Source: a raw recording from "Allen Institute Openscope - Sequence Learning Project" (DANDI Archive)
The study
Head-fixed mice on a running wheel passively watch three 2 s greyscale natural movie clips (A, B, C) while two-photon microscopy images four visual cortical areas at two depths each. Random-order sessions come before and after training on the fixed sequence A-B-C. The study asks whether cortical neurons come to predict a learned sequence.

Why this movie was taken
One of many recordings, not chosen for what it shows; a random-order session with no earlier training on record. Awake female mouse 677038, 92 days old (Cux2-CreERT2;Camk2a-tTA;Ai93), 34 min into the session; anteromedial visual cortex (AM), 173 µm deep. GCaMP6f in upper-layer excitatory neurons brightens when a cell fires. Left: fluorescence. Right: dF/F against each pixel's clip median, 0 to +50%. Flickering speckle is noise. Single plane, 1.2 µm pixels, 142 frames over 59.26 s (about 0.42 s each, 4 raw frames averaged), smoothed, motion-corrected. Running speed 0 throughout. Onsets (s): grey -1.3, 0.7, 2.7, 4.8, 10.8, 32.8, 36.8, 38.8, 48.8, 52.8, 56.8; A 12.8, 16.8, 20.8, 30.8, 40.8, 54.8; B 6.8, 14.8, 22.8, 28.8, 42.8, 44.8, 46.8; C 8.8, 18.8, 24.8, 26.8, 34.8, 50.8, 58.8.

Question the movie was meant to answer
Which cells, if any, change in brightness, when, and is there any relation to the clips or grey screen?

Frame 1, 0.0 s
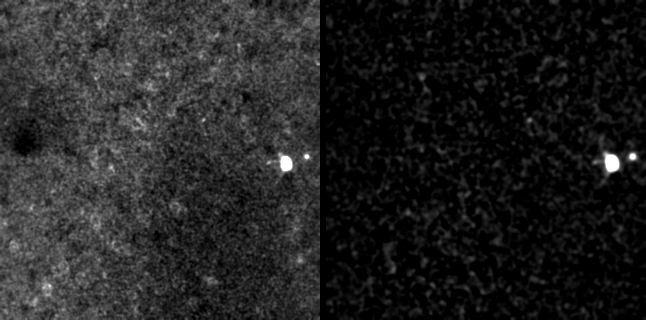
This patch of layer 2/3 in area AM contains excitatory pyramidal neurons carrying GCaMP6f. Spikes open voltage-gated calcium channels, calcium binds the sensor, and fluorescence rises quickly, then falls over roughly a second as calcium is cleared, so brightness is a delayed, smoothed report of firing. AM is a higher visual area, receiving input from primary visual cortex and also signals related to behavioural state. The experiment asks whether these cells respond to particular clips or to grey; with random order and no earlier training on record, a learned A-B-C prediction is not expected, making this a baseline.

The mouse is sitting still, 1.3 s into a grey screen, and the population is nearly silent except for one neuron firing strongly. Its soma is far above its own clip median in dF/F, so this is a transient rather than constant brightness, and calcium also fills short stubs of its dendrites. A small bright spot about 25 µm away is probably a dendrite of the same cell crossing the plane, though it could belong to another neuron. Other somata are faint rings, their nuclei lacking sensor, at resting calcium. The dark round gap is probably a blood vessel. The burst's onset precedes the movie, so its trigger is unknown.

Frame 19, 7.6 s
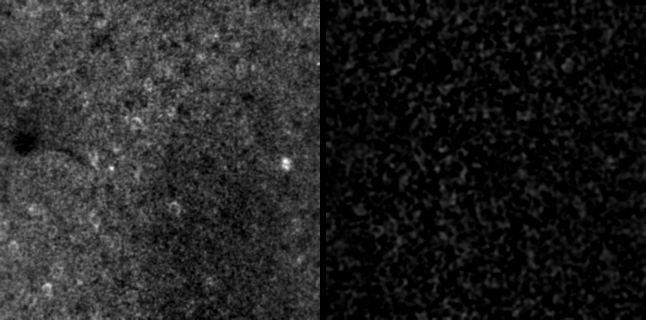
The strongly active neuron is winding down, but its firing probably came in more than one volley. Its somatic calcium stays near the measurable ceiling until about 4 s, then falls through the grey screen and nears its clip median by 7.6 s. The small neighbouring spot fades by 1.7 s, flares again weakly between 2.5 and 4.2 s with a peak at 3.4 s, then fades. Thin processes clear calcium faster because of their high surface-to-volume ratio, which fits the spot being a dendrite of this cell; its second flare then suggests renewed firing that the loaded soma hides. Slow clearance probably also contributes to the long somatic decline.

Other cells are busy during the same unchanging grey. Between 1.3 and 2.1 s four small structures or somata brighten strongly for a few samples, and one of them fires a second strong bout at 2.9-3.4 s. An elongated process fires at 0.4 and again at 4.2-4.6 s, and a soma fires alone at 5.9 s. With nothing changing on the screen, this points to ongoing internal activity.

Clip B began at 6.8 s. At 7.1 s a ring-shaped soma, the cell beside the vessel and a structure at the patch edge flash together, and all are quiet by 7.6 s. This could be a response to the start of B, but one coincidence cannot show it.

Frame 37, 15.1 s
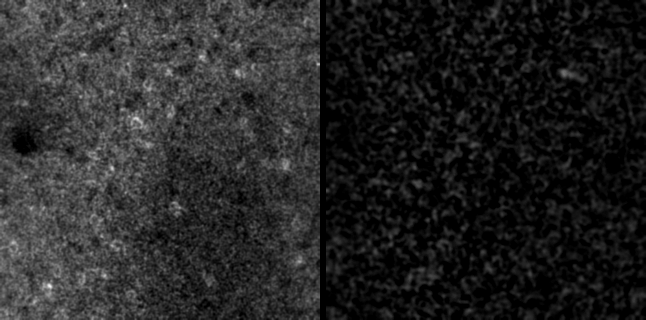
Firing stays sparse and brief, passing between cells instead of recruiting the population. The neuron beside the vessel, which flashed just after B began, shows a modest calcium rise again at 8.8 s, gone by 9.2 s. Clip C is only just starting, so any visual drive must have come from late clip B. At 11.3 s, half a second into grey, two small structures about 160 µm apart, probably dendrites or grazed somata, brighten strongly together. One is quiet by 12.2 s and the other nearly so by 11.8 s. Both also fired during the earlier unchanging grey, which favours spontaneous input over an offset response to C. At 13.0-13.4 s, 0.2-0.6 s into clip A, the more distant of the two fires strongly again, joined by a fainter small structure on the opposite side of the patch, and another site flickers at 14.3 s. These could be responses to A, but one of the cells is active without it. A faint patch at 15.1 s barely exceeds noise.

The persistently bright soma loses about half of its remaining fluorescence between 7.6 and 15.1 s while its companion spot stays quiet. It is therefore still clearing calcium, perhaps with declining firing.

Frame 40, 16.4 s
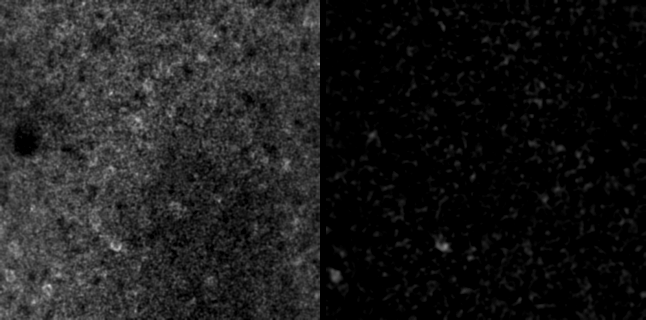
Several neurons fire in succession during clip B, though each activation involves only one or two cells. About 0.8 s into B, one soma and a second structure at the edge of the imaged patch brighten. By 16.0 s the edge structure is quiet and the soma is fading, while another ring-shaped soma rises sharply; by 16.4 s that one is declining as a fourth cell lights up. Rises within one sample and falls over about 0.4-0.8 s suggest short bursts of a few spikes. The faint patch at 15.1 s remains in place at 15.6 s, so it was probably weak real activity rather than noise.

In visual cortex, such a relay can arise when successive movie features drive differently tuned cells. However, none of these cells fired strongly during the previous B, the first of them had already fired in unchanging grey near 2 s, and that grey episode was at least as busy as this one. Spontaneous firing or trial-to-trial variability is therefore a strong alternative. Later B presentations will test whether these cells return in this order.

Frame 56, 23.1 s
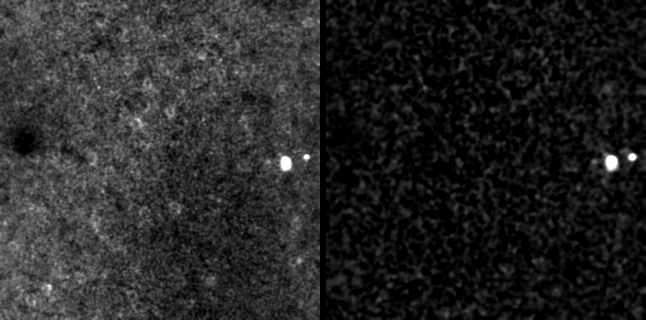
A strongly active pyramidal neuron now dominates the patch, and it is the one that burst at the start: soma and companion spot occupy the same places. At 21.0 s both are quiet. At 21.4 s, 0.6 s into clip A, the spot is already intense while the soma has barely begun to rise; the soma is partly loaded at 21.9 s and near the measurable ceiling from 22.3 s. The spot therefore leads by about one sample. A thin process should load with calcium faster than a large soma, so this lag need not mean that it fired first. Their second joint episode strengthens the case that the spot is the cell's own dendrite, and the growing somatic signal suggests sustained bursting. Clip A alone does not explain it: the cell stayed quiet through the two earlier As.

Elsewhere the relay seen in B ends late. Its fourth cell peaks at 16.8 s, as B gives way to A, and is gone by 17.7 s. Cells then fire singly: a soma near the patch edge in mid-A at 18.1 s, a ring-shaped soma strongly through mid-C at 19.8-20.6 s, and a small structure at 21.0-21.4 s, early in A, and again at 22.7 s. That structure was also active 0.6 s into the first A but not early in the second, so it is not a reliable A response. B has only just restarted, so its relay remains untested.

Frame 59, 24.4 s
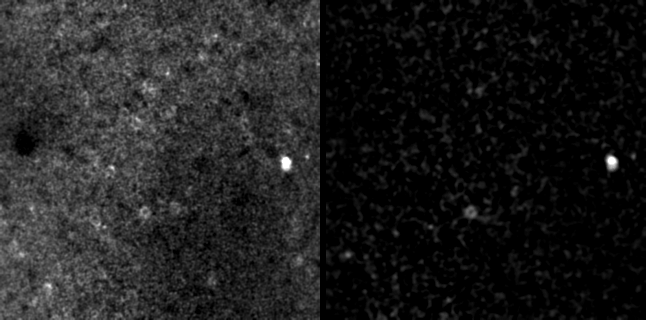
The large burst is probably ending early in clip B. The companion spot fades steadily from intense at 23.1 s to almost background at 24.4 s, while the soma stays strongly loaded and only begins to dim, unevenly, at the end. This repeats the fast-process, slow-soma decay of the first burst, further supporting the spot as the cell's own dendrite. Because dF/F saturates at +50%, the somatic decline could have started earlier unseen.

Elsewhere, the small elongated structure that fired in grey near 4 and 11 s, probably a dendrite or grazed soma, brightens about 0.7 s into B, shrinks by 24.0 s and is nearly gone at 24.4 s, suggesting a brief burst. A ring-shaped soma then rises modestly 1.6 s into B, alongside a fainter spot farther away. So B again coincides with sparse firing, but through different cells: none of the four that fired in succession in the previous B is active here. That argues against the earlier relay being a fixed response to B.

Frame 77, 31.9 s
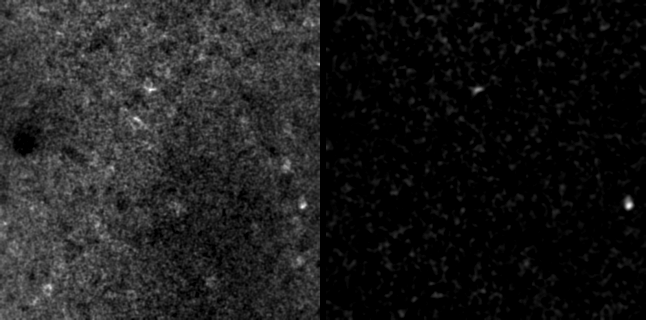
A second pyramidal neuron, about 50 µm from the large-burst cell and near the same edge of the patch, now fires in repeated bouts. The first is long: its calcium climbs from 25.2 s to a peak near 26.5-26.9 s and is almost gone by 28.2 s. A second bout is strong at 29.4-29.8 s and quiet by 30.7 s, and a third appears at 31.5-31.9 s. It also fired modestly in A at 18.1 s. The first bout spans two Cs, the second falls in B and the third in A, so no single clip explains them; fluctuating internal input or a feature shared by the clips could.

A ring-shaped soma that fired in mid-C near 20 s returns weakly late in B at 24.8 s, strongly 0.5 s into the second C, and again 0.6-1.5 s into B. At 29.8 s it, the edge cell and a third small structure are all strong at once, a brief moment of shared firing. These are not the cells of the first B relay. Small structures are active at 26.1, 26.9 and 31.9 s.

The large-burst neuron reaches its clip median by about 26.9 s and keeps dimming, roughly halving every 2 s, while its companion spot is quiet. Slow calcium clearance in the soma fits this best, with tapering firing as an alternative.

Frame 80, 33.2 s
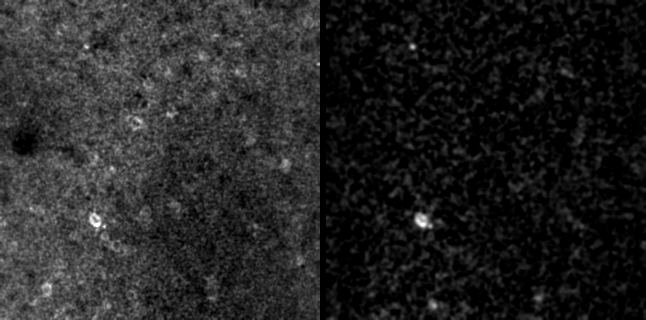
Firing passes to a different set of neurons as clip A gives way to grey at 32.8 s. The repeatedly active cell near the edge drops almost to baseline by 32.4 s, while the small elongated process stays weakly active and is quiet by 32.8 s. Around the transition, the ring-shaped soma that fired in C and B, a smaller structure and, more diffusely, a third soma brighten. The first two have largely faded by 33.2 s, but the third climbs to a strong transient. Its sensor-filled cytoplasm surrounds a dark nucleus, and a tiny adjoining spot is probably its own dendrite. This is the ring-shaped soma that flashed 0.3 s into the first B, so it is not tied to the A-to-grey switch. Three weaker sites also brighten then.

The strong cell's rise begins too close to the boundary to separate late-A drive from an offset response or spontaneous firing. No shared onset burst appears, so the screen change does not recruit the population broadly.

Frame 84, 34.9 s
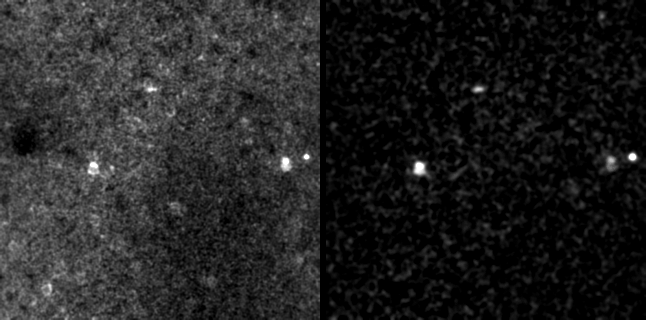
Firing moves through several cells during the grey screen, and the large-burst neuron starts a third burst. The ring-shaped soma keeps loading calcium until 33.6 s, 0.8 s into grey, so its firing outlasted clip A. It drops to a faint ring by 34.0 s, as expected after a brief burst.

Two adjoining somata, weakly active from 33.6 s, are clearer at 34.0 s. One then falls silent; the other dims before firing strongly at 34.9 s. That second soma also fired alone in grey at 5.9 s. The short elongated process activates strongly at 34.5 s and remains bright.

The large-burst cell's companion spot begins to rise at 34.5 s, while the screen is still grey, and is intense at 34.9 s with its soma only partly loaded. The spot again leads, strengthening its identification as a dendrite. Clip C began only 0.1 s before 34.9 s, so C did not start this burst. With earlier bursts during grey and A, internally generated activity seems more likely than clip selectivity.

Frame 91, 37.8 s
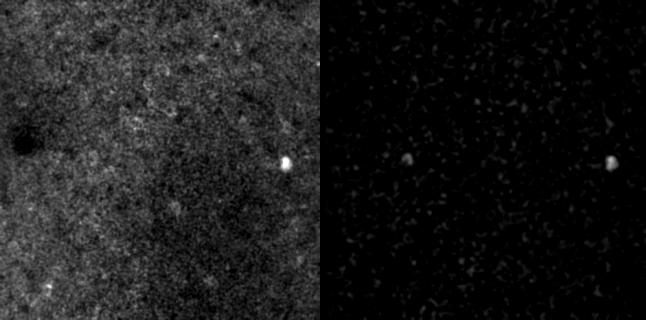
The large-burst neuron fires its third burst, and the calcium again moves through its compartments in the same order. The companion spot is intense from the outset, the soma becomes strongly loaded by 35.3-35.7 s, and a short dendritic stub fills by 35.7 s. By 37.0 s the spot and stub have fallen to background while the soma clears gradually, still elevated at 37.8 s. Three such episodes make the spot very probably this cell's own dendrite. The burst spans clip C and declines around the switch to grey, but it began too near C onset to be explained by C, and earlier C presentations evoked no comparable burst.

The two other structures active at 34.9 s are nearly silent at 35.3 s. The repeatedly active edge cell brightens late in C, at 36.1 s, together with a weaker ring-shaped soma, the one that fired at 33 s, and both are quiet by 37.0 s. About 0.6 s into grey, one soma activates modestly and is fading at 37.8 s. It is the soma that fired at 34.0 s, also in the first seconds of a grey screen, but it was silent in earlier grey periods. The grey screen again recruits few cells.

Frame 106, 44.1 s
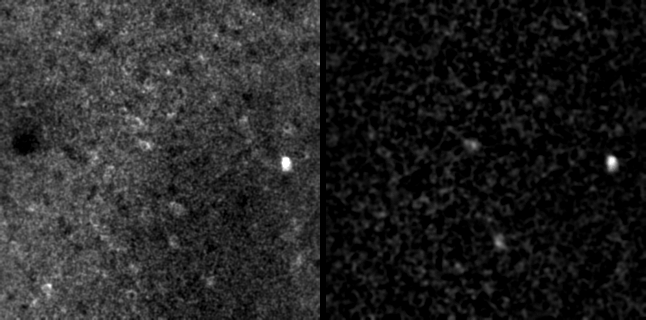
The large-burst neuron fires a fourth burst, and this one begins during unchanging grey. Its soma is still clearing calcium at 38.7 s, but by 39.9 s, 0.9 s before clip A, it is rising again and the companion spot is already intense. No new image preceded the rise, so internally generated drive is the likelier trigger, although A could have helped sustain it.

By 41.2 s the soma is strongly loaded and a stub opposite the spot has filled. The spot drops almost to background at 42.0 s and returns at 42.4-42.9 s while the soma stays saturated. The dendrite probably reveals a pause and a second volley that slow somatic clearance hides. The return starts 0.4 s before B, so B did not trigger it. By 43.3 s the spot is quiet, and by 44.1 s the soma is declining.

Elsewhere, a small distant structure, probably a process, brightens at 42.9 s, and two structures, probably somata, activate modestly 1.3 s into B. That again fits sparse firing, but not a confirmed B relay.

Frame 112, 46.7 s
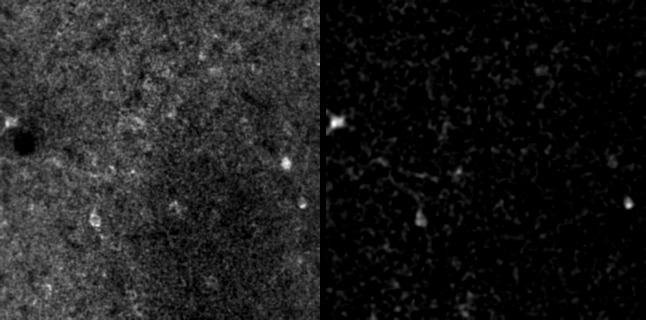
Firing passes rapidly between neurons during the second of two consecutive B clips, another busy B stretch, but not a clear repeat of an earlier order. A compact soma peaks 0.2 s after this B begins, probably too early for B onset alone to explain it. A weak central soma follows at 45.4 s, then an elongated soma at 45.8 s, together with the distant small process that also fired at 42.9 s. At 46.2 s the repeatedly active edge cell fires strongly. Most of these signals fade within one or two samples, consistent with brief bursts. The two structures active 1.3 s into the previous B do not return at 1.4 s here, so B alone does not reliably drive them.

At 46.7 s the ring-shaped neuron that fired across the A-to-grey switch near 33 s activates again. Its soma now looks pear-shaped because calcium also fills a long branching dendrite, showing the spread through its arbor. The cell beside the vessel, weakly active at 45.0-45.4 s, is now strong.

The large-burst soma declines almost to its clip median while its companion dendrite stays quiet, favouring slow clearance over continued bursting.

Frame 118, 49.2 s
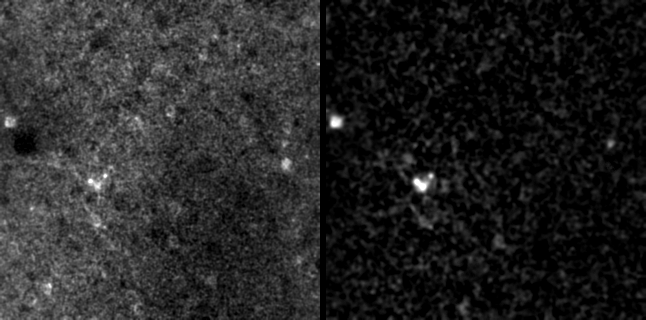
Firing subsides during the third consecutive B, then returns in several cells at its end, giving the best hint yet of a clip-locked response. The cell beside the vessel peaks at 47.1 s, together with a renewed bout of the edge cell, and is quiet by 47.9 s; it then fires strongly again at 48.8-49.2 s. The pear-shaped neuron, active at 46.7 s, also reappears at 48.8 s. The vessel-side cell has now been active around the end of all three consecutive Bs (45.0, 46.7-47.1 and 48.8-49.2 s) and of the first B (8.8 s), with a faint rise after the third (24.8 s). It was silent at the ends of the Bs at 16.8 and 30.8 s. A late B feature may drive it, unreliably, but slow waxing of its own excitability over these few seconds could do the same. The pear-shaped neuron is less convincing, since it also fired early in B, in C and across an A-to-grey switch.

A V-shaped structure near the pear-shaped soma strengthens at 49.2 s while that soma fades, so it is probably a neighbouring neuron; fainter activity at the same place was seen at 21.4 and 26.9 s.

A separate small spot about 24 µm from the large-burst soma flashes at 48.8 s and fades at 49.2 s. Neither that soma nor its companion dendrite responds, so it is probably a process of another cell.

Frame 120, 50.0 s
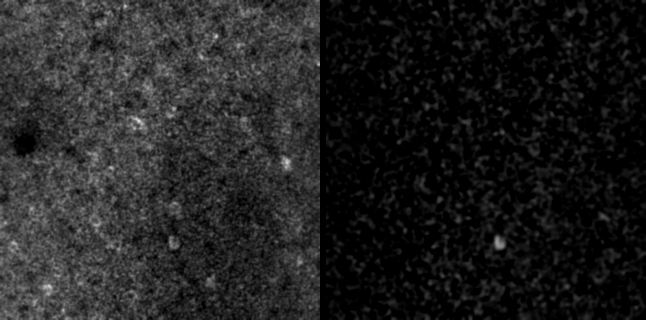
The late-B activity dies away during grey, and another neuron takes over. The vessel-side cell drops from strong at 49.2 s to weak at 49.6 s and baseline by 50.0 s, so its firing did not continue through the grey screen. This fits a brief late-B drive plus calcium clearance, without proving it. The V-shaped structure shrinks to a weaker rounded signal and is gone on the same schedule, as its thin arms clear before its body; a very slight focal shift could add to the change.

A ring-shaped soma farther from the vessel, barely active at 49.2 s, fires strongly by 49.6 s and is already dimming at 50.0 s. Its rise 0.4-0.8 s into grey suits a response to B ending or grey starting, but the same soma was active at 44.1 s, in the middle of a B, and not at the other switches to grey. Spontaneous firing is therefore at least as likely. Only one other soma, faintly, joins it.

The separate small spot near the large-burst cell is at background by 49.6 s, while that cell's own soma continues its slow decline and its companion dendrite stays quiet.

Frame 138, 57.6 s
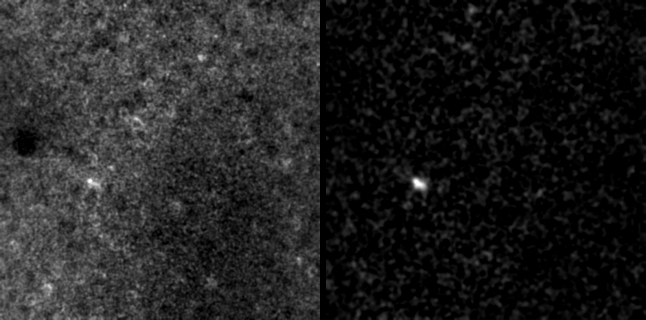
Firing stays sparse and moves between a few structures, with no shared response to C, A or grey. The ring-shaped soma that was fading at 50.0 s is quiet by 51.3 s. Half a second into clip C, the small elongated structure, probably a dendrite or grazed soma, brightens with the pear-shaped neuron, weakly, and the distant process that fired at 42.9 and 45.8 s. All three are near background by 52.5 s. The elongated structure returns strongly at 53.8 s, 1.0 s into unchanging grey, and is weaker 0.3 s into A. It has now fired in grey and in all three clips, which argues against selectivity and suggests internally driven bouts.

At 55.5 s, 0.7 s into A, two small structures near the vessel side of the patch brighten together. One of them was weakly active early in the first A, so it is a possible but faint A candidate. Late in A, at 56.7 s, a compact cell fires strongly and continues weaker into grey at 57.2 s.

The neuron that formed the V-shaped signal at 49.2 s brightens again as a curved rim at 56.3 s, and by 57.6 s, 0.8 s into grey, is compact and intense. Its rise began before the switch, so grey onset did not start it, though renewed firing could explain the increase.

The large-burst neuron shows no new burst. With no B shown, the late-B hint remains untested.

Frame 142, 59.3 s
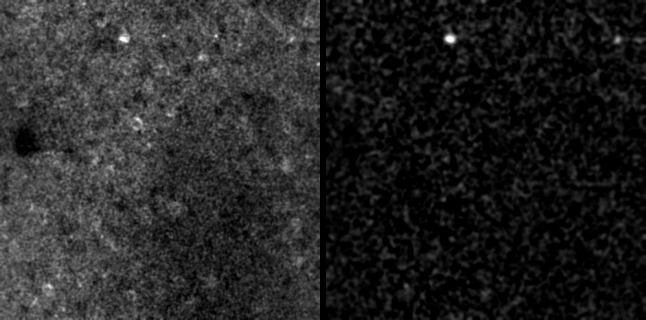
The neuron that fired across the A-to-grey switch stops firing strongly, and activity passes to other cells. Its calcium drops sharply between 57.6 and 58.0 s, lingers weakly at 58.4 s and is at background by 58.8 s, as expected for a short burst followed by clearance. During the same unchanging grey, two other sites, probably somata, become modestly active at 58.0 s and weaken or vanish by 58.8 s. Another soma rises briefly at 58.8 s, too close to C onset to be a response to it, again pointing to internally driven firing.

At 59.3 s, 0.5 s into C, a compact soma or process fires strongly, joined by a faint distant spot. It is the cell that fired late in A at 56.7 s, and it is not among the cells active at the same phase of the previous C. Together with a trace of activity already at C onset, barely above noise, this makes a second spontaneous bout more likely than a response to C.

The recording thus ends with sparse, largely unsynchronised firing. Late-B activity of the vessel-side cell is the best hint of clip locking, still unproven.

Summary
Layer 2/3 excitatory neurons in AM carry GCaMP6f. Spikes admit calcium, which brightens the sensor until the calcium is cleared. While this mouse sat still, activity was sparse but almost continuous, passing between one and a few cells at a time, in grey as well as during clips.

One pyramidal neuron dominated. It was already bursting at 0.0 s and burst again from about 21.4, 34.5 and 39.9 s. The soma took many seconds to clear, and a spot about 25 µm away, probably its dendrite, rose first and fell faster.

Most other cells fired in brief bouts, and many returned: a small elongated process about ten times, an edge cell repeatedly from 25.2 to 31.9 s and again at 36.1 and 46.2-47.1 s, and a ring- or pear-shaped soma at 7.1, 33.2-34.0, 36.1, 46.7 and 48.8 s. At the ends of three consecutive Bs (45.0-49.2 s) the vessel-side neuron fired. Neither clip changes nor grey recruited the population broadly: the background signal from the surrounding fine processes stayed within about 3.5% of its median.

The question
The movie answers this partly. It shows clearly that individual cells change brightness, and when. For most cells there is no reliable relation to the stimuli. The same test for repeat-locked activity that picks out many cells in area LM of this mouse (36 of 83 sites below p = 0.01) and in V1 of another (12 of 61) finds only 2 of 36 here, before allowing for the number of sites searched.

The large-burst cell started bursts in grey (34.5 and 39.9 s) and in A (21.4 s), and was already bursting in grey at 0.0 s, so no single stimulus explains it. The elongated process fired in grey and in all three clips. The best clip-related candidate is the vessel-side cell, active around the ends of four of seven Bs (8.8, 45.0, 46.7-47.1 and 48.8-49.2 s), faintly at a fifth (24.8 s) and not at 16.8 or 30.8 s. It also flashed 0.3 s into the first B. Allowing for the number of cells and time windows searched, chance would give as strong a match about one time in eleven. A weaker candidate is a small structure active early in some As (13.0-13.4 and 55.5 s). The order of cells seen in B at 15.6-16.8 s did not return. Prediction cannot be judged here.

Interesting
1. The spot and the large-burst soma separate in time: the spot leads at 21.4 and 34.5-34.9 s, flares at 3.4 s, and dips at 42.0 s before returning at 42.4 s. The somatic signal resembles a running sum of the spot's activity that leaks away over about 4 s (correlation 0.90, against 0.52 without the lag). This fits a dendrite of the same cell with faster calcium handling, though a second, tightly correlated neuron remains possible. I favour the dendrite. A z-stack tracing the process and fast multi-plane imaging would test it.

2. The large-burst cell has far longer episodes than its neighbours. It may receive persistent drive, clear calcium slowly, or be unhealthy or overexpressing sensor. The difference is clear; its cause is not. Targeted electrophysiology and histology of sensor level and nuclear filling could separate these. Synchronous epileptiform events were reported in 1 of 7 mice of this genotype (PMC5604087); none was evident here.

3. At 46.7 s the pear-shaped neuron's calcium extends along a branching process. Back-propagating spikes or dendritic spikes could produce this. I am fairly confident that it is a dendrite, but not of the mechanism. Fast line scans with somatic recording, then blocking somatic spikes, would test it.

